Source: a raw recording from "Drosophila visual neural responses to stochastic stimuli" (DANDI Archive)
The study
The authors alter ion channel expression in single cell types of the Drosophila motion-detection circuit and ask how the timing of excitatory and inhibitory inputs affects speed tuning. The direction-selective cells are T4 (light edges) and T5 (dark edges); T4 is excited by Mi1 and Tm3 and inhibited by Mi4 and CT1.

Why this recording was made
It is one of many across manipulated and control flies, not chosen for what it shows, and may be uneventful. This living female overexpresses the potassium channel slowpoke in Mi1. Two-photon imaging (930 nm) of the optic lobe records GCaMP6f in T4 and T5, brighter as calcium rises. Left: fluorescence. Right: dF/F against each pixel's 25th percentile, -65% (black) to +547.5% (white), dim pixels damped. The session included sine-wave gratings, but what was shown during this clip is not stored. The clip covers 0 to 59.69 s (raw frames 1-780 of 12762), 4 raw frames averaged per movie frame, about 0.31 s, assuming 13 Hz. Stored frames appear motion-corrected; 63 were moved back, so jumps and black margins can occur. Horizontal stripes or uniform flicker are probably stray stimulus light. Scale not recorded; orientation may be rotated or mirrored.

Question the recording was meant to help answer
How do T4 and T5 cells respond to visual stimuli when Mi1 is altered in this way?

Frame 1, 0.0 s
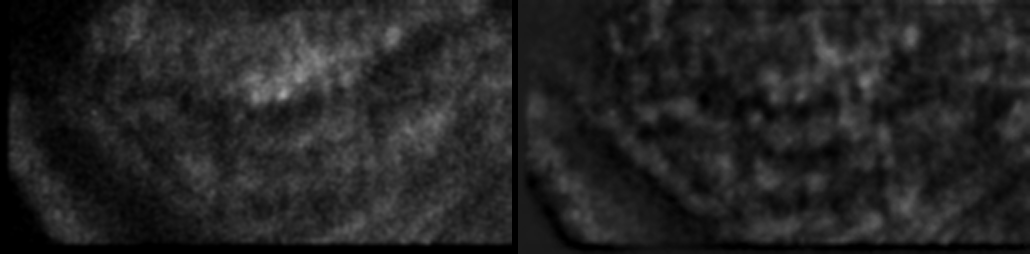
T4 and T5 are the fly's first direction-selective neurons. Known anatomy places T4 dendrites in medulla layer 10 and T5 dendrites in the first lobula layer; both send axons to the lobula plate, where four subtypes, each preferring one direction, end in four stacked layers (PMC7069908). Mi1 and Tm3 excite T4 while Mi4 and CT1 inhibit it, and the relative timing of these inputs helps set which speeds drive it best. Slowpoke is a calcium-activated potassium channel that speeds repolarisation in other neurons (PMC3628981), so extra copies in Mi1 probably change when excitation reaches T4. T5 lacks this direct Mi1 drive, making it a useful comparison if the two can be separated.

The GCaMP6f-filled processes form broad curved bands, probably layered axon terminals, with a separate strip across a dark gap that could be a dendritic layer or another terminal layer; the view alone cannot settle which. Most of the population sits near its low-calcium baseline, with weak, mottled dF/F. The brightest neuropil patch, in the middle of the upper band, is also raised in dF/F, to about 1.4 times its resting fluorescence and more in places, so it probably combines dense labelling with a moderate calcium rise. Whether a stimulus is on is unknown.

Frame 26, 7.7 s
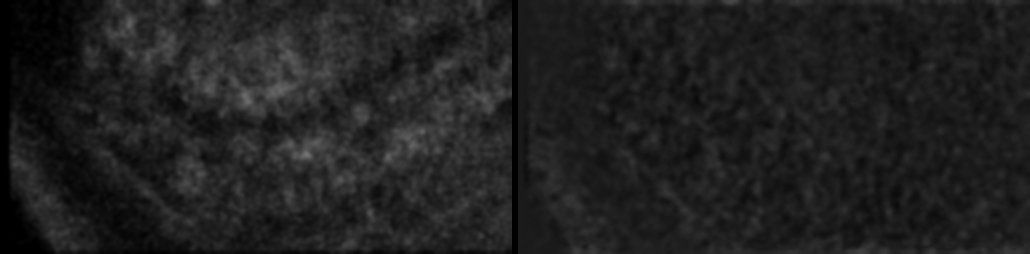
A strong calcium rise in the middle of the upper band ends within about a second, and the T4/T5 population then stays near its resting level apart from one weaker local rise. The upper patch peaks at 0.3 s at about 2.4 times its resting fluorescence, with a row of spots extending along the band, falls to 1.8 times by 0.6 s and fades through a broken ring at 1.2 s. Dense labelling cannot change this fast. Calcium entry and clearance fit, although mottled dF/F across the field suggests that tissue movement adds to the change.

From 3.4 to 3.7 s a small patch of processes in the lower band brightens in both fluorescence and dF/F while its neighbours do not, and it is gone by 4.0 s. A faint patch sits at about the same place before and after, so this is probably one or a few neighbouring terminals taking in calcium. The band texture changes in the frames that follow, so a shift in focal plane may have helped end it. A moving grating would be expected to recruit many columns of the preferred subtype; so isolated a rise fits spontaneous activity or a very local input better. By 7.7 s dF/F is low everywhere, with no sustained response to show how altered Mi1 affects T4.

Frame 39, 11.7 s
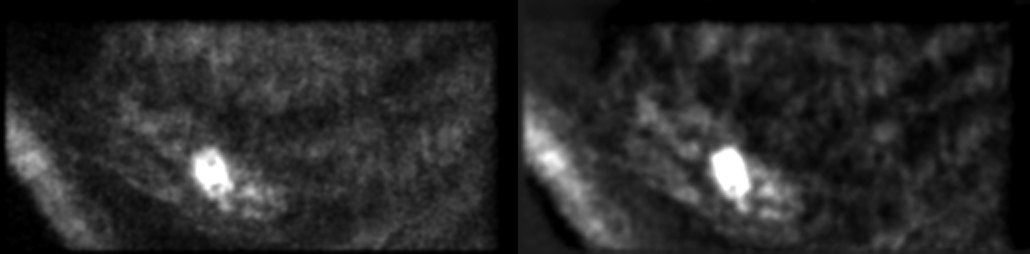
Small groups of T4/T5 processes light up one after another in different places, and strong calcium activity then starts at the tissue edge and moves into the lower band. From 8.0 s a tuft in the lower band brightens, a thin process runs from it across the gap at 8.6 s, and both are fading by 8.9 s, which looks like a brief calcium rise in one cell's arbor or a few. A patch at the far end of the band follows, strongest at about 9.5 s and gone from dF/F by 10.2 s.

The brain then moves: from 10.5 s the bands lose their resting texture and the separate strip brightens, so depth helps decide which structures appear. Yet the bright structures come in spatial order, with neurites and spots at the edge at 11.1 s, a row of spots farther along the band at 11.4 s and an intensely bright, sharp-edged body beyond them at 11.7 s. In five other flies of this dataset, controls included, calcium begins crossing the same band in the same direction at about this time, so a shared visual stimulus probably drives it. The body may be a strongly loaded terminal or a cell body. Nothing here isolates an effect of altered Mi1.

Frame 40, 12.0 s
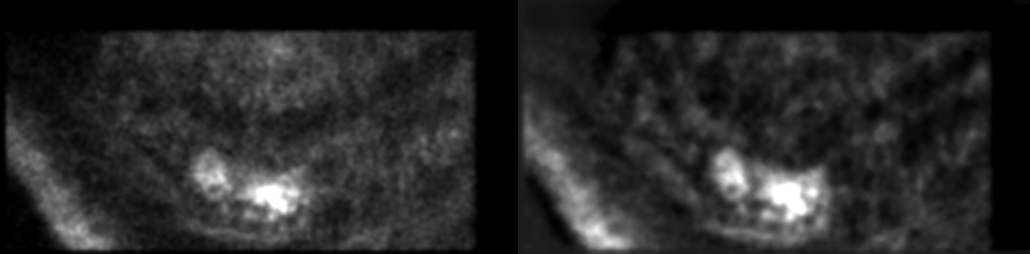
Activity passes from one small group of T4/T5 processes to its neighbour within about 0.3 s, moving along the lower band away from the tissue edge. The intensely bright body drops well below its peak in fluorescence and dF/F, while the clustered processes beside it, only moderately bright before, become the strongest signal in the field. The dimming body keeps its outline and an off-centre dark pocket in the same place, so it is the same structure, probably losing calcium; a fall this quick is plausible for GCaMP6f. The pocket could be an organelle-filled part of a large terminal or a nucleus, so it does not settle terminal versus soma.

Tissue movement contributes, because the widening correction margins show that the brain is still displaced, and a change in depth could alter how bright each structure looks. It probably does not set the order: the same band carries a wave in this direction at about this time in other flies of the dataset, some with almost no displacement. A moving visual feature crossing adjacent columns is therefore the likeliest cause. The rest of the band stays weak, as expected when only the columns under the feature respond. Control flies show the wave too, so its presence is not an effect of Mi1 slowpoke.

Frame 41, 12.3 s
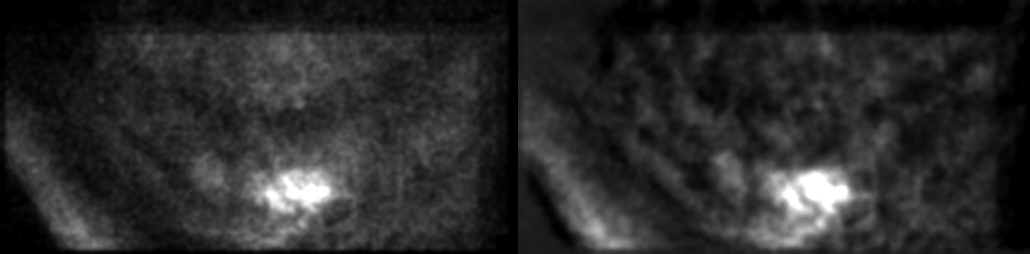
The calcium front keeps moving along the lower band, away from the body that lit first. That body stays in place and sinks almost to the level of the surrounding neuropil, while the cluster loses its near side and gains intensely bright lobes on its far side. Terminals in neighbouring columns loading and clearing calcium in turn would do this, and the pace matches the previous two steps.

The focal plane is also shifting: the separate strip dims over the same interval, a dark, thinly outlined profile appears beside the cluster, and the side correction margin shrinks. Sliding of bright processes through focus may exaggerate individual lobes, but by itself it would not be expected to reproduce a direction and timing seen in other flies of the dataset. The wider bands remain weak because the active zone is only a few processes wide at any moment. Since the wave also occurs in control flies, its presence says nothing about slowpoke in Mi1; only its amplitude, speed tuning or timing could.

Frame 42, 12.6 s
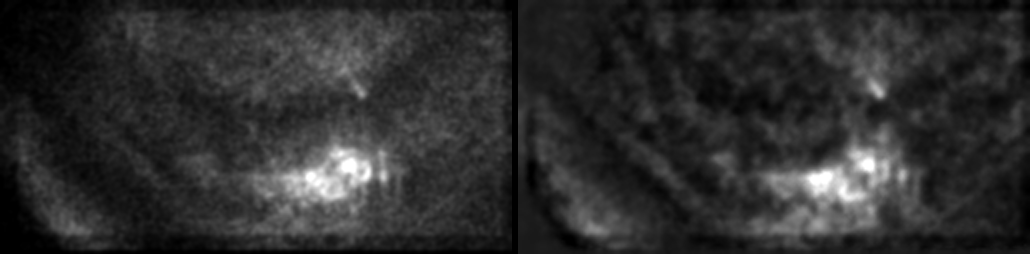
The calcium front reaches T4/T5 processes farther along the lower band while those behind it begin to clear. Within 0.3 s the compact, saturated cluster becomes a longer, slightly dimmer group, with a bright spot on the near side and a curved profile partly enclosing a dark centre, and the site just beyond it more than doubles in dF/F brightness. The thin parallel slivers on the far side may be duplicate edges from averaging displaced raw frames.

A short neurite also appears in the upper band, opposite the advancing front rather than at a random place, so input to the same columns may be reaching both bands. The separate strip fades and the top correction margin shrinks, so the brain is still shifting and outlines should be read with care. The curved profile could be GCaMP6f-filled cytoplasm around a nucleus, or terminals around an unlabelled process. Movement alters what each process looks like, but calcium passing from column to column explains the order better.

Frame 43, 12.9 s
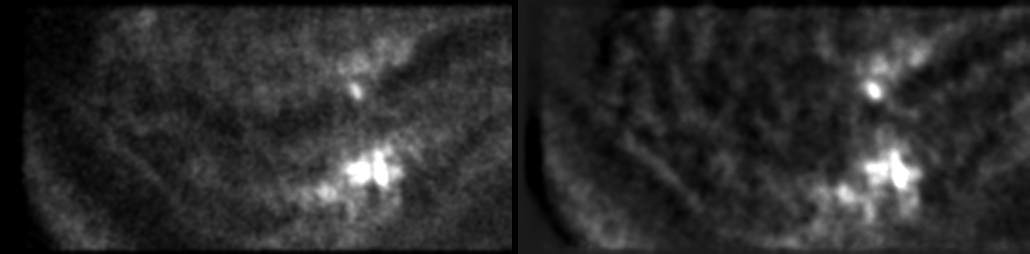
Calcium is rising in T4/T5 processes on both sides of the dark gap as the wave reaches matching positions in the two bands. In the upper band, the short neurite seen at 12.6 s becomes a compact, much brighter spot in almost the same place, and a diffuse patch of neuropil beside it brightens along the band's edge. In the lower band, the curved profile breaks up and the signal gathers into two intense lobes on the far side, leaving a dimmer spot on the near side, so the front is still advancing.

The two foci sit roughly opposite each other, so input to corresponding columns probably drives both bands. A tilted bundle crossing the focal plane could look similar, and the wide side margin has returned, showing that the brain is still displaced. The loss of the parallel slivers supports their being averaging duplicates. The neuropil away from the front stays weak, as a narrow moving feature would leave it, and no effect of Mi1 slowpoke can be read here.

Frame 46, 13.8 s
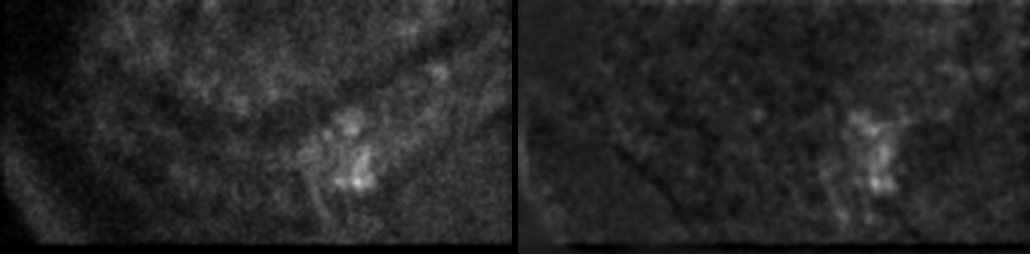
The calcium wave has stopped part-way along the lower band, and T4/T5 processes on both sides of the dark gap are losing calcium. Between 12.9 and 13.2 s the upper spot and the near-side lobe of the lower cluster fade almost together, while one elongated process at the final position stays bright. The bands and correction margins barely shift in that step, so clearance and pumping of calcium within about 0.3 s is the likeliest cause and is plausible for GCaMP6f. From the tissue edge to this point the wave took about two seconds.

The brain jumps again at 13.5 s, as a thin branched neurite appears above the remaining bright process, so that change is less trustworthy. By 13.8 s the wide side margin has gone and the dF/F mottling has flattened, suggesting that the tissue is nearer its usual position. A small cluster still stands above baseline there, so these processes hold or renew calcium after the front has ended. The stop could mark the end of the stimulated columns or of the stimulus. It leaves the effect of Mi1 slowpoke unresolved.

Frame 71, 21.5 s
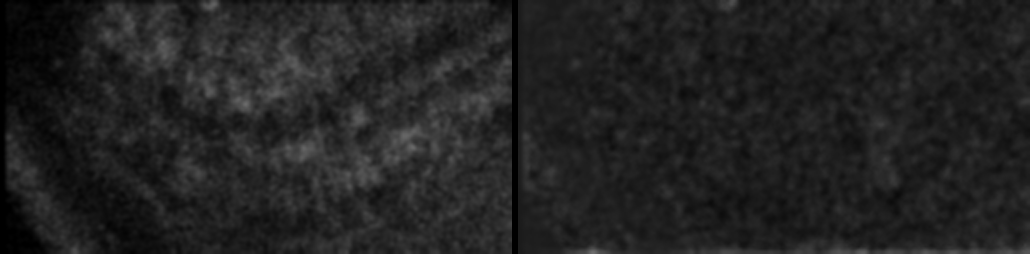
The T4/T5 processes where the wave stopped take up calcium repeatedly for about six seconds before the population returns to rest at 21.5 s, with flat dF/F and the bands' earlier texture regained. The cluster brightens again at about 14.5 and 15.4-16.0 s, is a single spot at 16.3 s, and stays weak to 18.8 s while a patch farther along the band is bright. At 19.1 s two intense, joined lobes appear at about the original site, leaving only a faint loop at 20.3 s.

Repeated calcium entry into one arbor or a few neighbouring terminals is the better explanation. The brain is still moving, and the bands lose their texture again from about 17.5 to 19.4 s, but the cluster is bright both when the texture is near normal, as at 15.7-16.0 s, and when it is not, as at 19.1 s. It is also weak in both states, so focus alone does not set its brightness. Depth can still change its outline, and the single spot at 16.3 s coincides with a jump. The same processes firing again without a new wave suggests local or spontaneous drive. Nothing here reveals an effect of Mi1 slowpoke.

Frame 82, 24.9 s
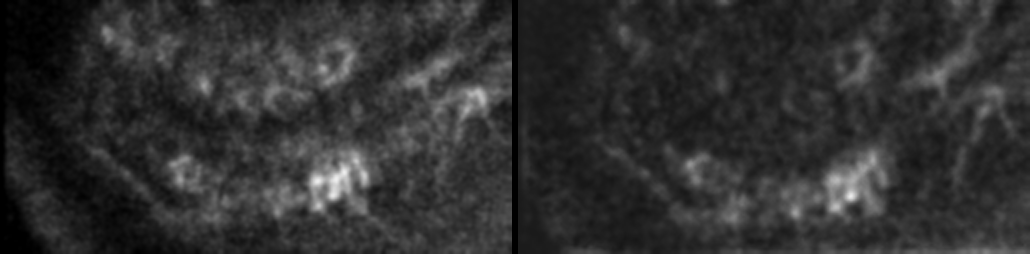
Local calcium rises pass along the T4/T5 layers in order, as expected for a moving visual feature crossing retinotopic columns. Processes at one end of the lower band and in a thin band above them peak together at 22.8 s and fade by 23.4 s. Activity then starts at the opposite end, at the tissue edge, with a spot at 23.1 s and a thin outer process and an upper-band patch at 23.4 s. It fills the neighbouring lower band at 23.7-24.0 s and reaches the middle by 24.9 s as the first cluster dims to a faint ring. Each site is near its peak for a second or less.

The bands keep their resting texture, so calcium rather than depth drives this. The wave runs in the same direction and in the same outer part of the lower band as the one at 11-13 s, so the same terminals probably prefer this direction. Five other flies of the dataset, controls included, also carry a wave this way at about this time, which makes spontaneous activity unlikely. T4 and T5 are not separated, so this does not show what slowpoke in Mi1 changes.

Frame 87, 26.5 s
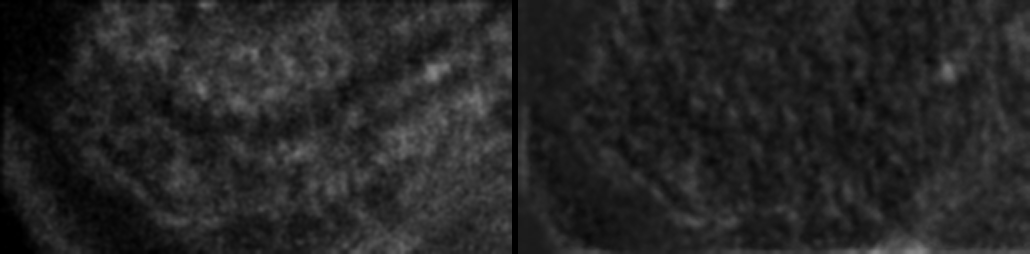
T4/T5 processes at matching positions on both sides of the gap load calcium together, then the wave ends and most local activity clears within about 0.6 s. At 25.2 s one side of the upper-band ring flares while the lower cluster opposite it stays strong, and a faint thin process lies between them through 25.5 s. That process may be a neurite linking arbors of the same cell or column, so shared input to both bands is likely, as it was at 12.9 s.

Both sites dim sharply by 25.5 s and are almost gone by 25.8 s. The lower cluster fades as the same set of parallel processes, which favours calcium clearance in place, although the broader texture later becomes smeared and a small depth change may add to the loss. By 26.5 s only a spot in the thin band and a fading outer process stand out.

The wave stops at nearly the place where the one at 11-13 s stopped. A repeatable end point fits the limit of the stimulated columns, or of the columns whose terminals lie in this plane, so it does not weaken the case for a moving feature. The near-simultaneous fading could mean that drive stopped, but it cannot be tied to Mi1 slowpoke.

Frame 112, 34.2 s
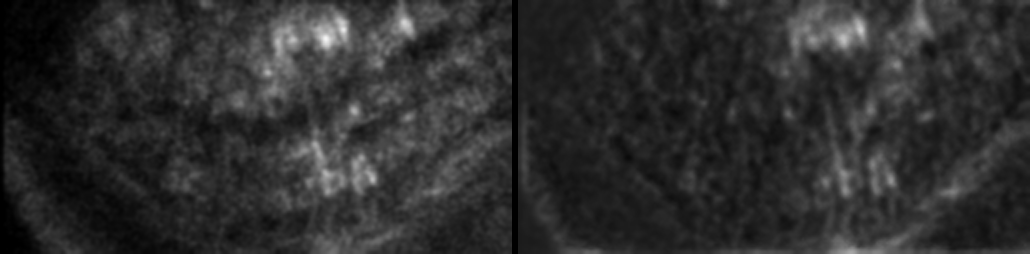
Two fixed groups of T4/T5 processes in the upper band load calcium repeatedly and partly in alternation, and a new wave then enters from the far end. After faint activity at the far end at 27.7 s, both groups brighten at 28.3 s. The one nearer the tissue edge leads at 28.9 s and is strong again at 29.8 and 31.4 s; its mid-band neighbour peaks at 30.5 s and more weakly at 33.2 s. Each keeps its internal pattern and place, so calcium entry and clearance explain them better than depth change. A weaker patch in the lower band brightens opposite whichever upper group is strongest, so the two bands probably share columns or cells.

These sites trade brightness without travelling, and similar activity at this time is not evident in other flies of the dataset, so repeated local or spontaneous drive fits better than a feature crossing columns.

At 33.8 s the upper band lights at its far end, and by 34.2 s activity has reached mid-band, with thin neurites lit in the gap and lower band below it. This front moves toward the tissue edge, opposite to the waves near 12 and 24 s. T4 may still signal motion despite slowpoke in Mi1, but T5 could account for this response.

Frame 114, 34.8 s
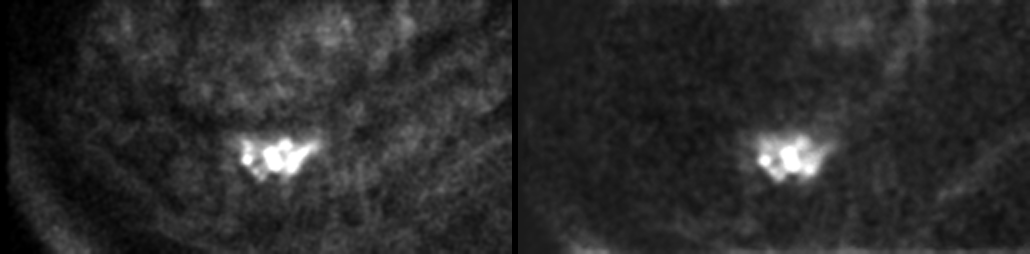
The calcium front crosses into the lower band and runs toward the tissue edge, the reverse of the waves near 12 and 24 s. Just beyond the parallel neurites lit at 34.2 s, a V-shaped group goes from near baseline to the top of the dF/F range by 34.5 s. By 34.8 s one arm stays lit in place while several lobes brighten beside it, so the active patch widens along the band, away from those neurites. The lobes are probably terminals or arbor branches of a few cells, with lightly labelled tissue between them.

This activity occupies the inner part of the lower band, nearer the gap, whereas the two earlier waves ran through its outer part. That separation is what neighbouring lobula plate layers with opposite preferred directions would produce; in other work the two horizontal layers, preferring front-to-back and back-to-front motion, lie side by side (PMC8769539). The upper-band cluster and the parallel neurites fade over the same 0.6 s, so the two bands do not simply rise and fall together. Flatter surrounding dF/F suggests the tissue is nearer its usual position, favouring calcium entry. Direction selectivity is therefore probably present in this fly, but T4 and T5 could each supply it.

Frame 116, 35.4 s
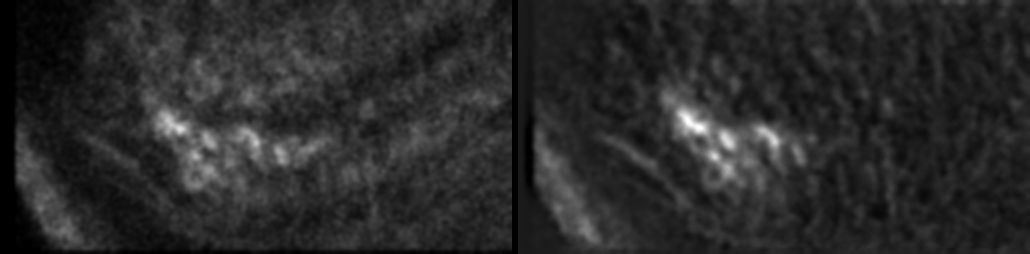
Calcium activity keeps travelling along the inner part of the lower band toward the tissue edge. T4/T5 processes ahead of the saturated lobes begin to load at 35.1 s, with fainter signal extending deeper into the band. By 35.4 s the strongest dF/F lies farther on, in an elongated process beside smaller spots and a ring-like profile. Behind this front the original lobes dim, yet the slanting arm at the trailing edge keeps its place, which favours calcium clearance there over tissue sliding past.

This ordered recruitment fits a visual feature crossing neighbouring columns in the direction these terminals prefer. Five other flies of the dataset, controls included, carry a wave the same way at about this time, so spontaneous spread is unlikely. Movement also contributes at 35.4 s: the background becomes streaked, the side margin widens and a thin neurite appears in the gap, so the strip's simultaneous brightening is uncertain. Without the stimulus speed, the wave cannot be used to read speed tuning or any change made by Mi1 slowpoke.

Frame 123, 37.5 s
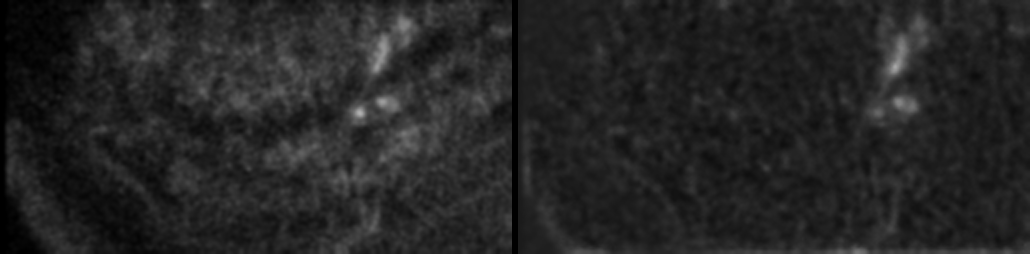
The sweep of calcium through the T4/T5 layers reaches the tissue edge and stops, and after a pause one small group brightens alone in the upper band. By 35.7 s the strongest dF/F lies farther along, in processes where the bands curve toward the edge, while the lobes behind have dimmed. That group weakens by 36.0 s and is nearly at baseline by 36.3 s. GCaMP6f can plausibly fall this fast, but the strip dims and the streaked background clears meanwhile, so the tissue is also shifting and part of the strip's brightness was probably movement.

The field is almost quiet until faint signal appears toward the other end of the upper band at 36.9 s. An elongated process there brightens by 37.2 s, joined by two spots across its border with the gap by 37.5 s, with little change in background texture, favouring calcium entry.

These processes do not yet recruit neighbours along the band, so they look like one or a few arbors responding on their own rather than the start of a wave. T4 and T5 contributions, and any Mi1 slowpoke effect, remain unresolved.

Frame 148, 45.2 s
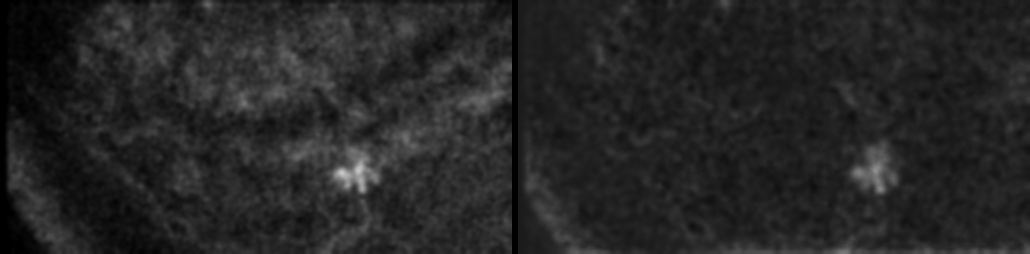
The T4/T5 processes return to resting calcium, and only later does one small arbor become active. The upper-band process and the two spots beside the gap stay bright to 37.8 s and have faded to a faint trace by 38.8 s. dF/F is flat at 40.0 and 41.2 s with the resting band texture intact, so the silence is real rather than a loss of focus. No wave crosses the bands, so the rise at 37.5 s was an isolated local event.

After a movement artefact at 42.8 s, parallel processes in the lower band brighten modestly at 44.0 s and form a strong, lobed cluster by 44.9 s that is already dimming at 45.2 s. A thin neurite runs from it away from the gap, suggesting branches or terminals of one or a few cells loading calcium. The cluster lies at about the site that stayed active from 13 to 20 s, so the same arbor may be involved. A brighter strip means depth may contribute a little. Mi1 slowpoke's effect remains unresolved.

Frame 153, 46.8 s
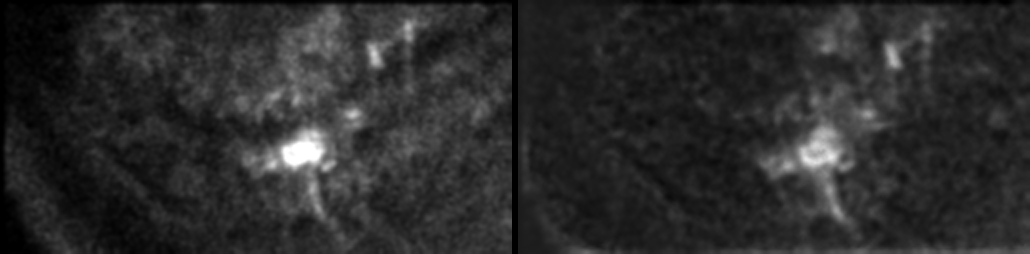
One local calcium event ends, and a new wave then begins in T4/T5 processes toward the far end of the layers. The lobed cluster in the lower band fades in place and is nearly gone by 45.8 s. The bands keep their texture, so calcium clearance probably dominates, though the strip also dims.

By 46.2 s two short upper-band processes and a fainter patch are bright, one of them at about the place lit at 37.5 s. A spot between them and the gap and a compact lower-band group follow at 46.5 s. By 46.8 s that group is stronger and has recruited a neighbour on its far side, toward the tissue edge, while the upper processes dim. Its neurite resembles the earlier cluster's, but the group lies farther along the band and nearer the gap, so it is probably a different arbor.

The order fits a moving feature crossing columns in the same direction as the wave at 34-36 s. Large correction margins at the onset mean the brain jumps just then, so the first frame may miss or add processes. Other flies of the dataset, controls included, carry a wave this way within a second or two of this time. Mi1 slowpoke's effect remains unresolved.

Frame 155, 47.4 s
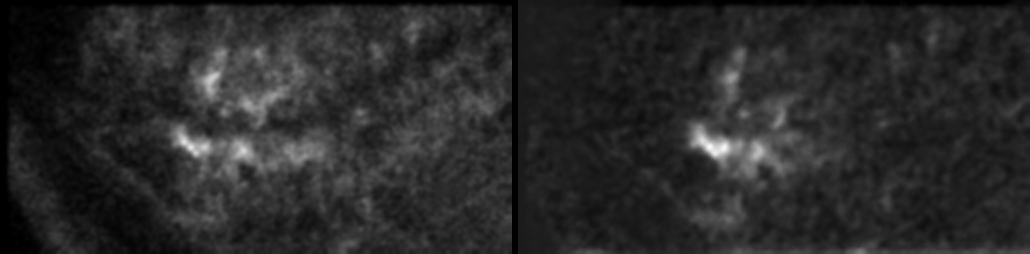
A wave of calcium is crossing the T4/T5 layers toward the tissue edge, advancing in both bands almost in step. In the lower band the saturated group dims by 47.1 s as processes ahead of it load, and by 47.4 s a jagged terminal or branch farther on dominates. In the upper band an angled neurite lights at 47.1 s, then fades as an elongated process ahead of it brightens.

The structures left behind, including the two upper processes and the lower neurite, fade where they stand. Clearance behind a moving front therefore explains this better than tissue shift. Neighbouring columns driven in turn by a moving visual feature is the likeliest cause. In the lower band the front runs through the inner part, as it did at 34-36 s and unlike the oppositely directed waves near 12 and 24 s, so terminals preferring this direction are probably responding. A faint patch beyond the lower band, on the side away from the gap, is the hooked end of the thin outer process that lit at 23.7 s, so this process joins waves in both directions.

The matched fronts support retinotopically aligned input to both bands. Control flies show such a wave too, so its presence is not an effect of Mi1 slowpoke.

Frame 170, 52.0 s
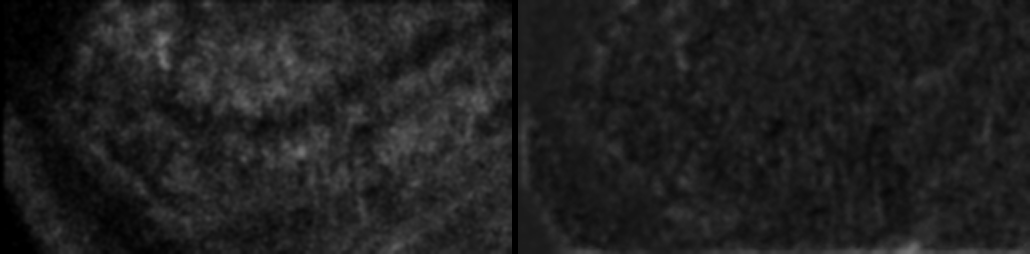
The calcium wave reaches the curved tissue edge and ends there, and a few T4/T5 arbors then become active on their own before the population goes quiet. By 48.0 s the upper and lower bands are active closer to the edge, the jagged process that led at 47.4 s has dimmed, and the thin outer process below the lower band is bright along most of its length. It is the same process that lit at 23.4-24.0 s, so it takes part in waves of either direction, although a correction margin at 48.0 s means depth may add to its brightness.

Most of this has cleared by 48.9 s, with the outer process fading more slowly. At 49.8 s spots in the upper band at the far end, a patch across the gap and a short process farther out are bright, while the hooked inner end of the outer process rises again. They weaken by 50.5 s and are near baseline at 52.0 s, with no sweep between. The upper spots lie where the wave began at 46.2 s, so these arbors respond again without a new wave, which favours local or spontaneous drive. Mi1 slowpoke's effect stays unresolved.

